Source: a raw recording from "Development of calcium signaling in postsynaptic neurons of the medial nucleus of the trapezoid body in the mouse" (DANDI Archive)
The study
The medial nucleus of the trapezoid body (MNTB) is an auditory brainstem relay of glycinergic neurons, each driven by a giant glutamatergic synapse, the calyx of Held. The authors imaged calcium in brainstem slices from mice aged one day to three weeks, spanning hearing onset at about day 12, while giving transmitter receptor agonists or trains of electrical stimuli.

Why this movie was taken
It is one of many recordings made to compare calcium signalling across ages. Here, an MNTB slice from a postnatal day 14 mouse (sex not recorded) was given stimulus trains; the attached analysis lists 10, 50 and 100 Hz, but stimulus times and order are not stored. Left: widefield fluorescence of GCaMP (brighter when calcium rises), fixed contrast, no bleaching correction. Right: dF/F against each pixel's running 40 s median after linear detrending, black -2.4%, dark grey none, white +7.1%; slow or sustained changes are suppressed. Paired light and dark edges there suggest movement; bands or uniform shifts may be optical. Motion was not corrected. Two raw frames are averaged per frame, about 2 s apart, 0 to 356.6 s; pixels binned 2x2. Scale and orientation unknown. The recording was not selected for its content and may be uneventful.

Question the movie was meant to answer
Does calcium in MNTB cells at this age change during electrical stimulation, and if so where, when and by how much?

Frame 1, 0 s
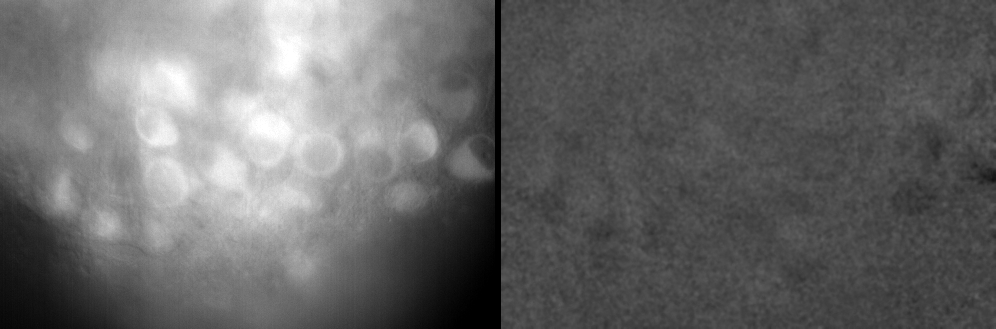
The tissue is a relay of MNTB principal neurons, round glycinergic cells that each receive one calyx of Held. In this synapse, a presynaptic spike normally releases enough glutamate to fire the postsynaptic cell one for one. Calcium then enters the soma, mainly through voltage-gated channels opened by spikes and partly through glutamate receptors, and is cleared by buffers, pumps and mitochondria. Trains at 10, 50 and 100 Hz test whether entry outpaces clearance two days after hearing typically begins, when, in other work, shorter spikes and strong buffering tend to limit calcium build-up.

About a dozen somata are distinguishable here, over a haze from out-of-focus cells and neuropil. Several hold GCaMP in a cytoplasmic crescent beside a dim, off-centre nucleus, as expected for these neurons and for an indicator largely kept out of the nucleus. Others are pale discs with thin rims, perhaps swollen or cut through differently. Brightness mixes indicator amount, depth and calcium, so bright cells are not necessarily active.

The network appears to be at baseline: dF/F is near zero, and no soma stands out as rising. Faint dips around cells at one edge of the field could be slightly lower calcium or a small shift of the tissue.

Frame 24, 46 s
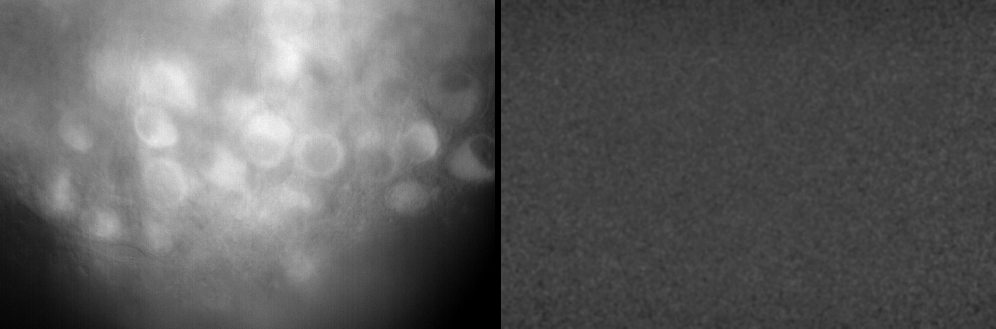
The MNTB neurons stay at rest through these 46 s, with no soma showing a transient calcium rise. dF/F remains near zero over cells and neuropil alike, so any train given in this period did not load the somata with enough calcium to detect. Sparse spiking could still pass unseen: single-spike calcium can be small and brief, and each displayed frame averages two exposures.

The dips around cells at one edge fade within about 16 s and do not return. Neurons recovering from slightly low calcium could do this, but early settling of the slice or uneven bleaching against the fitted baseline is more likely, since the surrounding neuropil starts slightly above baseline and relaxes too.

GCaMP fluorescence falls modestly across the tissue, and some pale cells lose contrast at their rims. A shared decline fits bleaching, perhaps with slight focus drift, better than all the neurons lowering calcium together.

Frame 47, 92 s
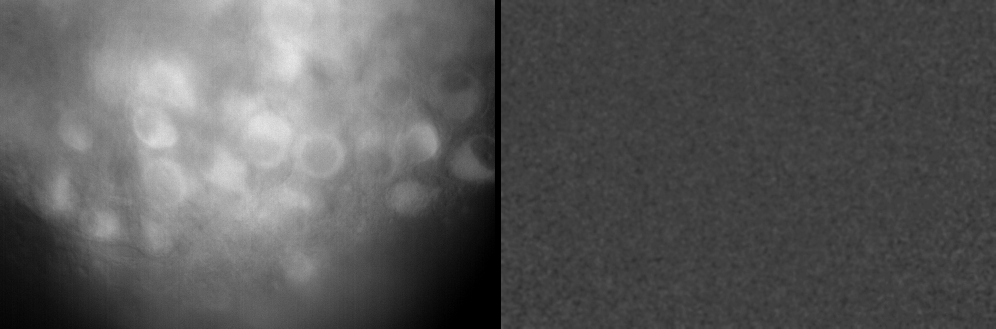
The MNTB neurons remain at resting calcium through most of this second interval, and no sharply focused soma rises or falls out of step with its surroundings. From 60 to 64 s dF/F lifts by about a third of a percent across the whole field, then dips just below baseline by 68 s. The lift spans somata, neuropil and the dim margin, follows the resting brightness of the tissue and has the same profile as small field-wide dips earlier, so a lamp fluctuation explains it better than synaptic drive.

One patch among the blurred cells between the ring-shaped cell and the edge cells does more. It rises about 0.4% above its surroundings at 60–64 s, several times the spread of comparable sites, and subsides over the next few seconds while the slice is nearly still. An out-of-focus neuron, or fibres around it, gaining calcium could produce such a focal signal, so it is a weak candidate for a response, although without stimulus times it cannot be tied to a train.

GCaMP continues its slow shared dimming, while the crescents and rims keep their shapes, consistent with bleaching rather than cells swelling or losing calcium control. For the focused somata, either no train was given, or its fibres did not drive them, or the calcium entry was too small or brief to register.

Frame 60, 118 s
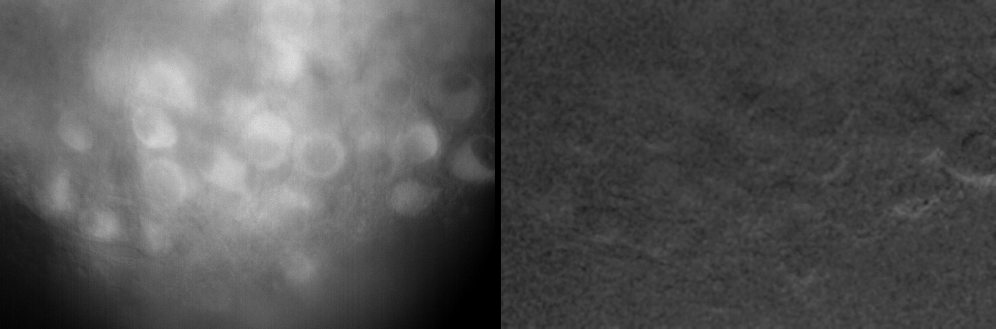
The MNTB neurons still show no convincing calcium response; instead, the slice itself is creeping. Somata have drifted toward the dim margin since the recording began, by no more than a few percent of a soma width, and the pace does not quicken in this interval. From about 104 s, several somata on one side of the field nevertheless gain thin bright arcs along the rim facing the margin, and these strengthen steadily to 118 s. In the large crescent-shaped cell at the edge, dF/F falls around the nuclear border as its outer rim brightens, as expected for cytoplasm and dim nucleus displaced together from the baseline picture. Since the cells are not moving faster, the running baseline probably exaggerates the creep here. Fainter arcs on the ring-shaped cell and fine streaks in the neuropil suggest that much of the tissue is involved.

Calcium entering during a train should fill the cytoplasm and rise quickly, then decay, rather than ramp for 14 s on the same side of neighbouring cells. Swelling would push rims outward all round. Slow mechanical relaxation or perfusion drift is therefore likelier, though it could mask a small calcium rise. The brief field-wide dip near 100 s again suggests illumination.

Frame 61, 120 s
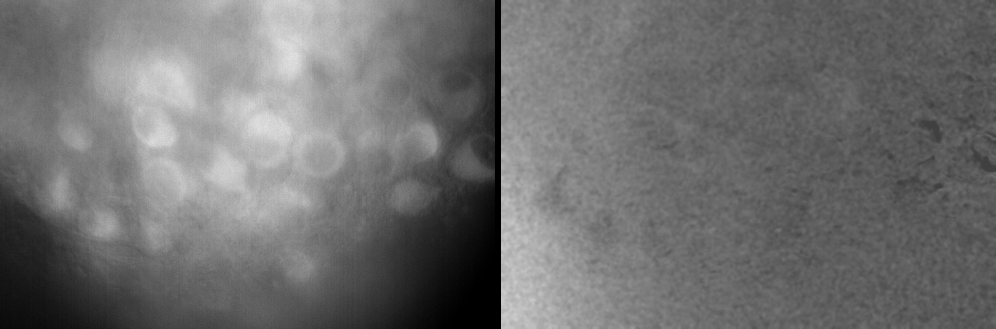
A diffuse signal jumps across the whole slice within about 2 s, while the focused MNTB somata give no convincing response of their own. dF/F rises by roughly 1% around the edge cells and about 4% on the opposite side. Calcium entry driven by the calyces should single out the GCaMP-filled cytoplasm of recruited cells, yet no focused soma clearly exceeds its surroundings and several rise less. The exception is again the blurred patch between the ring-shaped cell and the edge cells, about 0.3–0.4% above its neighbours, near the limit of what other sites show.

The rise looks strongest in the nearly cell-free margin because that ground is dim to begin with; the largest gain in fluorescence is in the adjoining tissue. An even veil of stray light would not follow tissue in this way. Fluorescence from active fibres, neuropil or cells on that side, in or beyond the view, spread by scattering, is therefore at least as likely, so a train may be starting now. Activity-driven changes in scattering, or light from a moving electrode, remain possible.

At the opposite edge, the earlier bright rim arcs give way to darker patches near zero on parts of the same somata. The tissue there has shifted by a few percent of a soma width, so these need no local fall in calcium.

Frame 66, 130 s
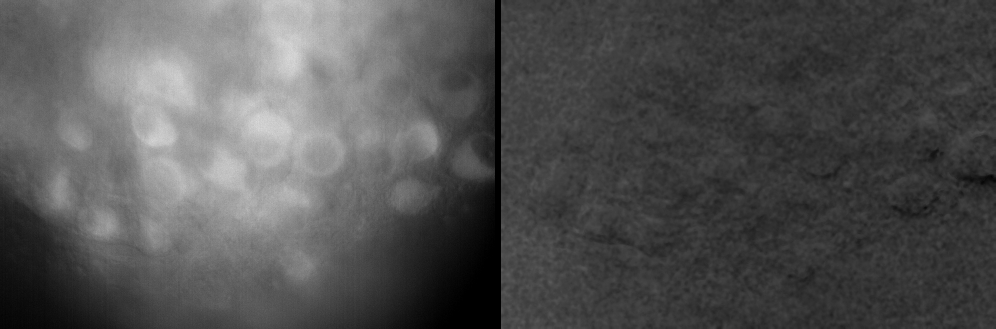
The slice is pulled away from the dim margin and only begins to return, while the focused MNTB neurons still show no calcium rise of their own. By 122 s, somata across the field have brightened on the side away from the margin and darkened on the side facing it, and the fibrous tissue border shows similar paired edges. The displacement peaks near 124 s at roughly a fifteenth of a soma width, and only about a fifth of it has been recovered by 130 s. The relief in dF/F fades faster than that, so its disappearance does not mean the tissue is back in place.

The broad lift is at full size by 120–122 s, before the displacement peaks, and falls with a time constant of about 3–4 s, so little is left by 130 s. A quick rise followed by gradual decay fits GCaMP clearing calcium in out-of-focus tissue better than a lamp or stray light that simply switches on and off. Activity-driven scattering could behave similarly. Focused somata still do not fill above their surroundings. Stimulation could have triggered both the signal and the movement, and very small calcium transients may be hidden.

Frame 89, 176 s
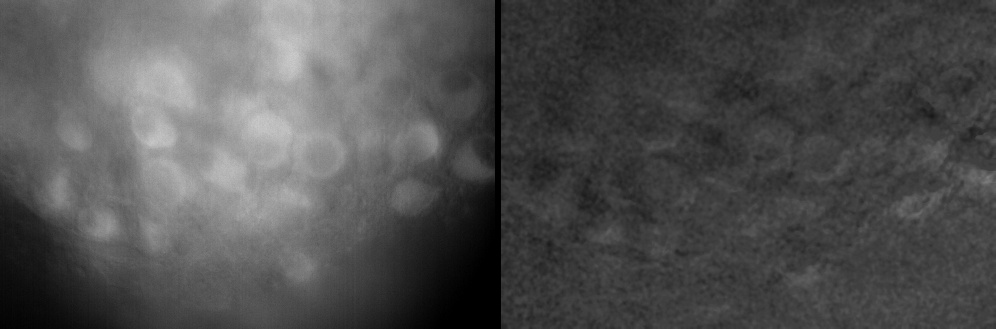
The MNTB neurons stay at resting calcium, with neither somata nor neuropil departing from baseline beyond small field-wide dips near 148 and 171 s that suggest illumination. The rim patterns left by the earlier slice movement are gone by 138 s, and no soma shows a delayed calcium rise, so that disturbance left no sign of lasting overload. The slice itself is not yet back: its somata drift slowly toward the dim margin throughout, and about 70% of the earlier displacement has been recovered by 176 s, as expected of elastic tissue relaxing.

From about 168 s dF/F again shows relief although this drift does not quicken. The same edge cells as before 118 s brighten, mainly on the parts facing the dim margin, while the crescent-shaped cell darkens around its nuclear side. Somata nearer the margin gain faint patches, and dark patches form in the gaps between cells. A running baseline that no longer matches the drifting tissue could create this pattern. A slow calcium rise in the lower edge cell cannot be ruled out, since much of its soma brightens. However, spike-driven calcium should fill the cytoplasm evenly and rise quickly, and here the growth is gradual and patchy.

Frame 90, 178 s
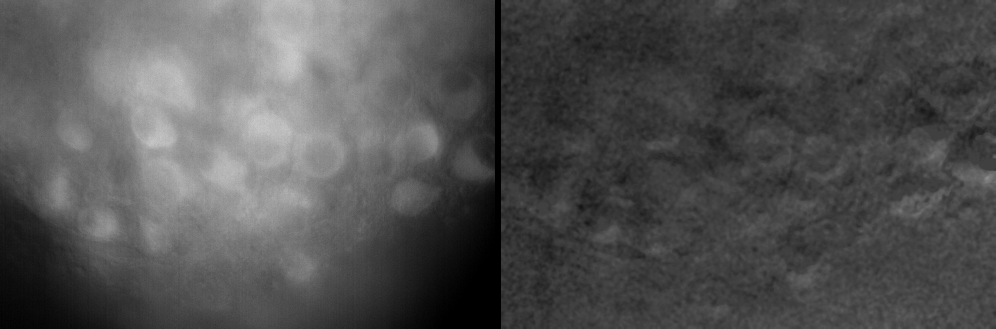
The MNTB neurons still show no calcium rise of their own. The slice keeps relaxing toward the dim margin over these 2 s by less than a hundredth of a soma width, while the apparent relief grows slightly. In the large crescent-shaped cell, dF/F falls further along the nuclear border while the cytoplasm facing the dim margin brightens, which fits the whole cell lying a little nearer the margin than in its baseline picture.

The lower edge cell, where a slow calcium rise was left open, now looks more like a displaced cell. Its gain stays on the side facing the margin, ends at a sharp rim and is paired with a darker band on the opposite side, whereas calcium entering through spike-opened channels should lift the whole cytoplasm. The ring-shaped cell, a soma near the margin and the fibrous border also gain faint edges, so much of the slice is probably involved. There is no abrupt, slice-wide lift like the one at 120 s, and no sign yet of a train loading these cells.

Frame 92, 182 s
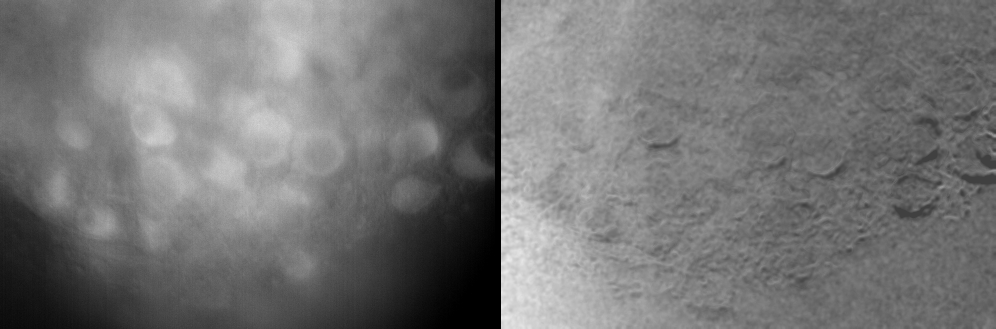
The slice is again caught up in a diffuse signal and a displacement, without a rise in the focused MNTB somata themselves. dF/F lifts broadly by 180 s and further by 182 s, by about 1.5% around the edge cells and up to about 5% on the opposite side, where tissue again gains more fluorescence than the nearly cell-free margin. Over the same 4 s the somata shift by a few percent of their width away from that margin, leaving dark arcs on the sides facing it. Calcium entry through spike-opened channels should fill the GCaMP-bearing cytoplasm, yet once the shift is allowed for no focused soma clearly rises above its surroundings. The blurred patch between the ring-shaped cell and the edge cells does so again, by about 0.3%, near the limit of what other sites show.

This closely repeats the 120–124 s event about a minute later, and the patch also rose at 60 s, although the field-wide lift then looked like lamp fluctuation. Such regularity suggests a timed trigger, possibly stimulation, with out-of-focus fibres or cells gaining calcium on the side away from the edge cells. Stray light remains possible, and motion could hide small transients.

The relief before each event is partly a baseline effect, because the real drift beneath it is slow and steady. The flat patches at 180 s sit near zero, so they do not mean lower calcium.

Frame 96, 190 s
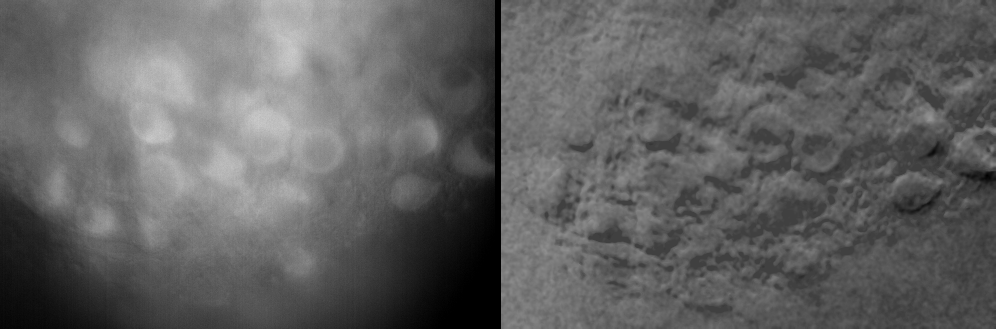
The slice completes a second cycle of brightening and movement, and the focused MNTB neurons still show no clear calcium rise separable from it. By 184 s the somata have shifted about an eighth of a soma width away from the dim margin, brightening on their far side and darkening on the side facing it, with matching paired edges along the fibrous border. The broad lift reaches almost its full size by 182 s, before most of this displacement, and roughly halves by 190 s. The tissue recovers more slowly, so the cell relief is still present at 190 s, especially in the lower edge cell.

This order, light first and full displacement second, repeats the 120–130 s event and strengthens the case for a timed trigger, perhaps stimulation. The gradual decay fits GCaMP clearing calcium from out-of-focus tissue, but it does not identify the cells, and the focused somata take no visible part. In hippocampal slices, changes in transmitted light that depend on cell swelling also follow afferent trains for several seconds (PMC3585794), so scattering is a rival explanation. The flat patches between cells sit near zero, so they do not mean calcium fell, and small somatic responses could be hidden.

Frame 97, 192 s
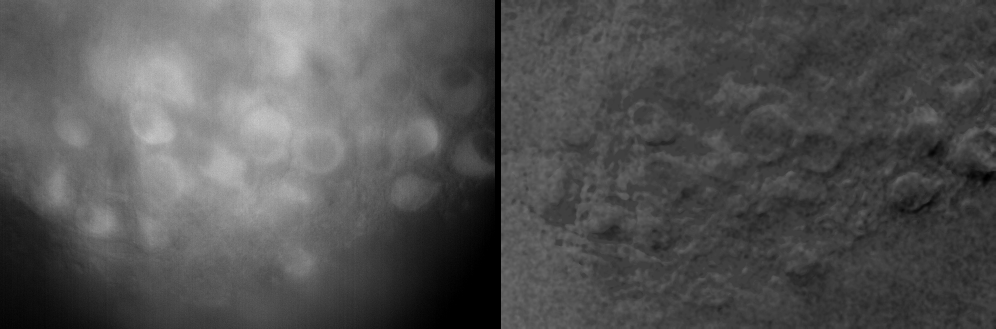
The slice loses most of the remaining field-wide lift within these 2 s, while the MNTB neurons stay slightly displaced and show no calcium rise that outlasts it. Neuropil, somata and the nearly cell-free margin all drop together, by about 1–1.7%. The drop is largest where the tissue is brightest, like the earlier field-wide dips and unlike the lift itself, which was strongest on the side away from the edge cells. Calcium clearance should vary between cells and proceed at each cell's own rate, so this shared step is probably a dip in illumination laid over a slower fade that was already under way.

With the lift mostly gone, the displacement stands out: thin crescents on the margin-facing side of several somata now fall below baseline, and the edge cells keep paired bright and dark rims. One crescent-shaped cell shows cytoplasm slightly above its nucleus, which sits near zero. Residual cytoplasmic calcium could do this, but nearby neuropil is about as bright, so it is weak evidence of a response.

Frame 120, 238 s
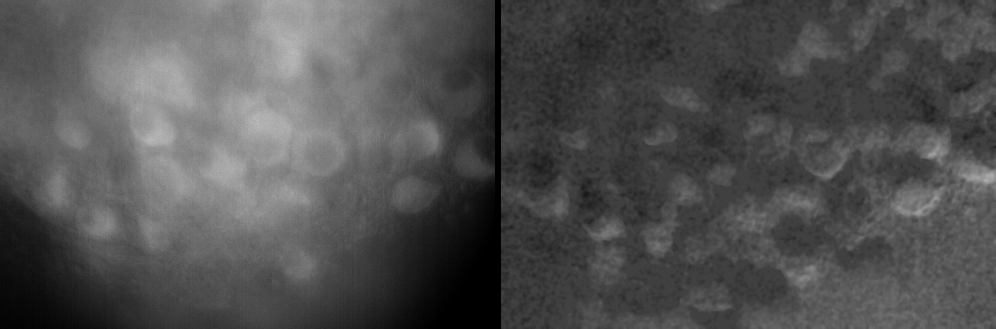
The MNTB neurons show no lasting calcium load after the second disturbance: by 200 s dF/F is almost flat, and it stays so through 216 s. The slice meanwhile keeps relaxing, and the somata regain roughly two fifths of their second displacement toward the dim margin by 238 s, steadily and without a new onset. From about 222 s an apparent rise builds slowly over 16 s. This time it fills much of the lower edge cell and picks out many somata across the slice, a pattern more cell-like than before and what GCaMP in the cytoplasm would give. However, GCaMP fluorescence itself shows no matching brightening, the ring-shaped cell gains only an arc facing the dim margin, and the cell-poor margin near the edge cells lifts too.

Again the build-up starts roughly 20 s before the next disturbance would be due, near 240 s. The creep is real but slow, and it cannot by itself produce so much relief so suddenly; a median baseline reaching into later frames could make cells look raised before they dim or shift. A slow calcium rise is possible but unsupported, and a train-driven one should start faster.

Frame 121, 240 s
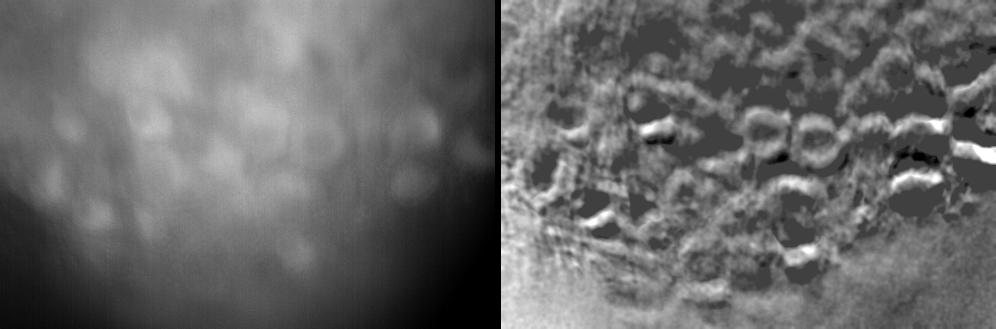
The whole slice lurches on schedule, a third time about 60 s after the last, carrying the MNTB neurons away from the dim margin. Between these frames the edge cells and the ring-shaped cell move by about a quarter to a third of a soma width, and their rims blur from focus change or motion during exposure. A bright cytoplasmic arc near the fibrous border now lies over tissue that was dimmer, while its former place falls to near zero. Calcium entry would instead brighten that cytoplasm in place.

dF/F also lifts broadly, again most on the side away from the edge cells, including the cell-poor margin there. Defocused tissue light spilling into the margin could contribute, alongside scattered fluorescence from active fibres or cells out of focus. Lift and displacement share this 2 s step, so their order cannot be read here. The timing and the repeated gradient favour an external trigger, possibly stimulation, but the movement is large enough to hide a genuine somatic transient, so the neurons' response remains unreadable here.

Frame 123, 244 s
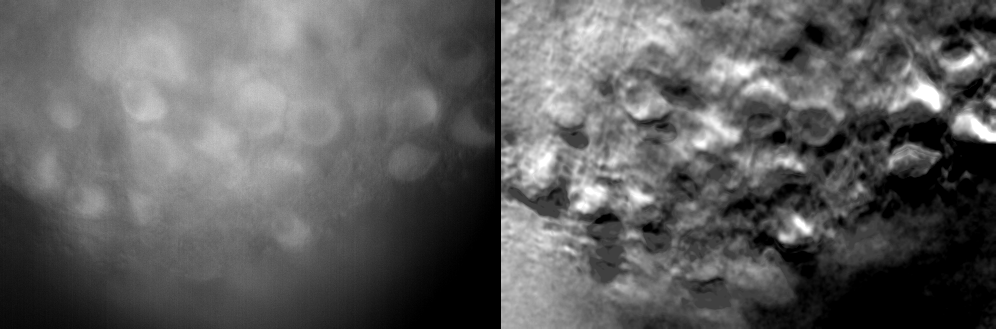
The slice keeps sliding away from the dim margin, and the MNTB neurons' calcium remains unreadable beneath the motion. The lower edge cell ends about half a soma width from its 240 s position, with most of that travel in the first 2 s. Cells on the opposite side move about three quarters as far, so the tissue pivots or stretches. Rims, pale nuclei and margin fibres sharpen, so focus is changing or motion blur is easing.

Several somata now brighten in dF/F, and the lower edge cell is filled almost throughout, as calcium entry could produce. But these cells have moved onto ground that was dimmer and come into sharper focus, so their gains need no calcium rise.

The margin splits: near the edge cells it falls below baseline, while its other end stays bright. Retreating tissue haze would explain the fall, so a broad lift alone cannot account for this event. Calcium loss in that cell-poor region is unlikely.

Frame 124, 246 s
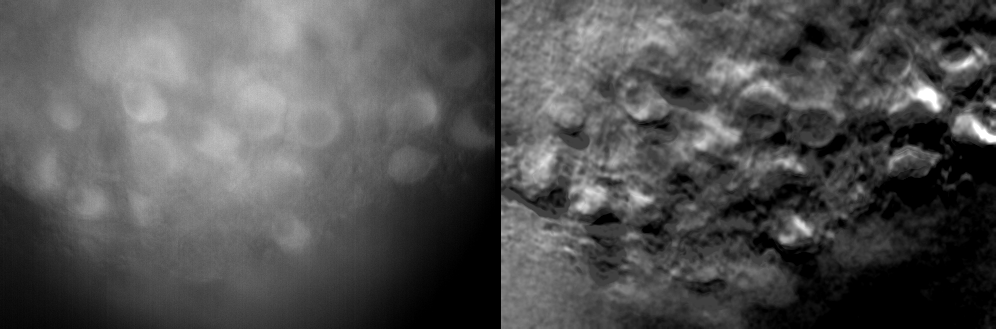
The slice has reached its furthest point and just begun to swing back, and a broad signal over the MNTB neurons fades. The crescent-shaped cell away from the edge and its round neighbour keep the same outlines and nuclear borders, returning by only a few percent of a soma width. Even so, fluorescence drops by about 1–1.7% across their cytoplasm, the surrounding neuropil and the still-bright end of the cell-poor margin. The cells barely moved, so this fall is largely separable from displacement.

Spike-loaded somata clearing calcium would dim too, but at differing rates. The drop is nearly even across the field, much like the step at 192 s, so a dip in illumination probably accounts for much of it, on top of a genuine fade of the lift that is clearest at the far end of the margin. Out-of-focus active neuropil could be the source of that fade.

The somata that still stand out, including the filled edge cells, retain their paired dark borders. Their remaining brightness mainly records where the cells now sit, and gives no firm evidence of sustained calcium.

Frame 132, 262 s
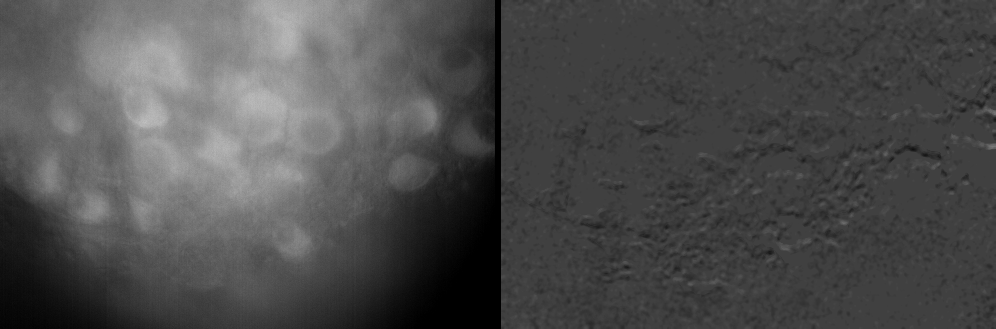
The slice relaxes after the third disturbance, and the MNTB neurons drift back toward the dim margin without showing a calcium response. The lower edge cell recovers roughly a fifth of a soma width, quickly until about 252 s and then more slowly, as elastic tissue would if released from a pull, and neighbouring somata follow. The ring-shaped cell and nuclear borders stay intact and become clearer, with no sign of swelling.

The dF/F signal fades over somata, neuropil and margin together, including the margin region that had been below baseline, and is almost flat by 262 s. Spike-loaded cells clearing calcium would not pull a negative region upward at the same time. Much of this flattening probably comes from the running median adopting the post-movement positions about 20 s after the lurch, mirroring the 20 s build-up before it. Flat dF/F therefore cannot prove that calcium returned to its earlier level, but GCaMP fluorescence shows no separate somatic decay.

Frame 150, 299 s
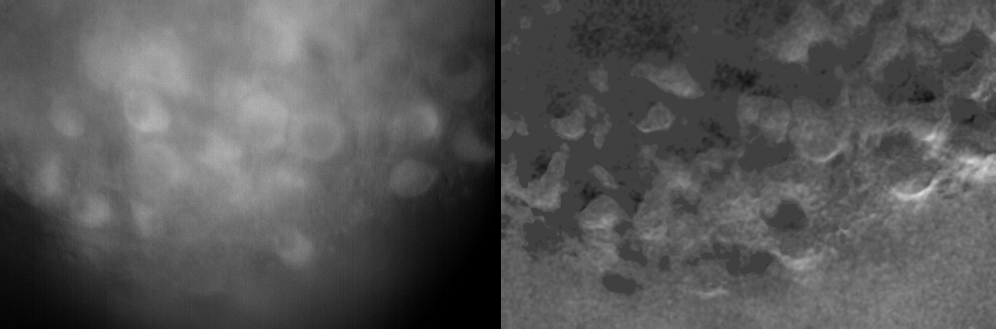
The MNTB neurons stay quiet after the third disturbance: dF/F is almost flat to 280 s, with no delayed somatic rise. The slice keeps relaxing, and the lower edge cell, the ring-shaped cell and the soma nearest the margin drift between about an eighth and a fifth of a soma width toward the dim margin, mostly by 286 s. Bright arcs grow on their margin-facing rims from about 284 s, when this real creep is already slowing, so the running median probably exaggerates it.

By 299 s, almost 60 s after the third lurch, the slice enters a fourth disturbance. Fluorescence lifts broadly, by about 1% on the side away from the edge cells and less toward them, before the somata have moved measurably; their rims only soften slightly. So the lift is not simply produced by displacement, and the gradient matches earlier events. Several somata fill in dF/F as well, as calcium entry could cause, but their GCaMP fluorescence shows no matching gain and neighbouring neuropil also rises. A baseline containing later, displaced frames could produce these patches. The repeated timing supports an external trigger, possibly stimulation; a small calcium response remains unresolved.

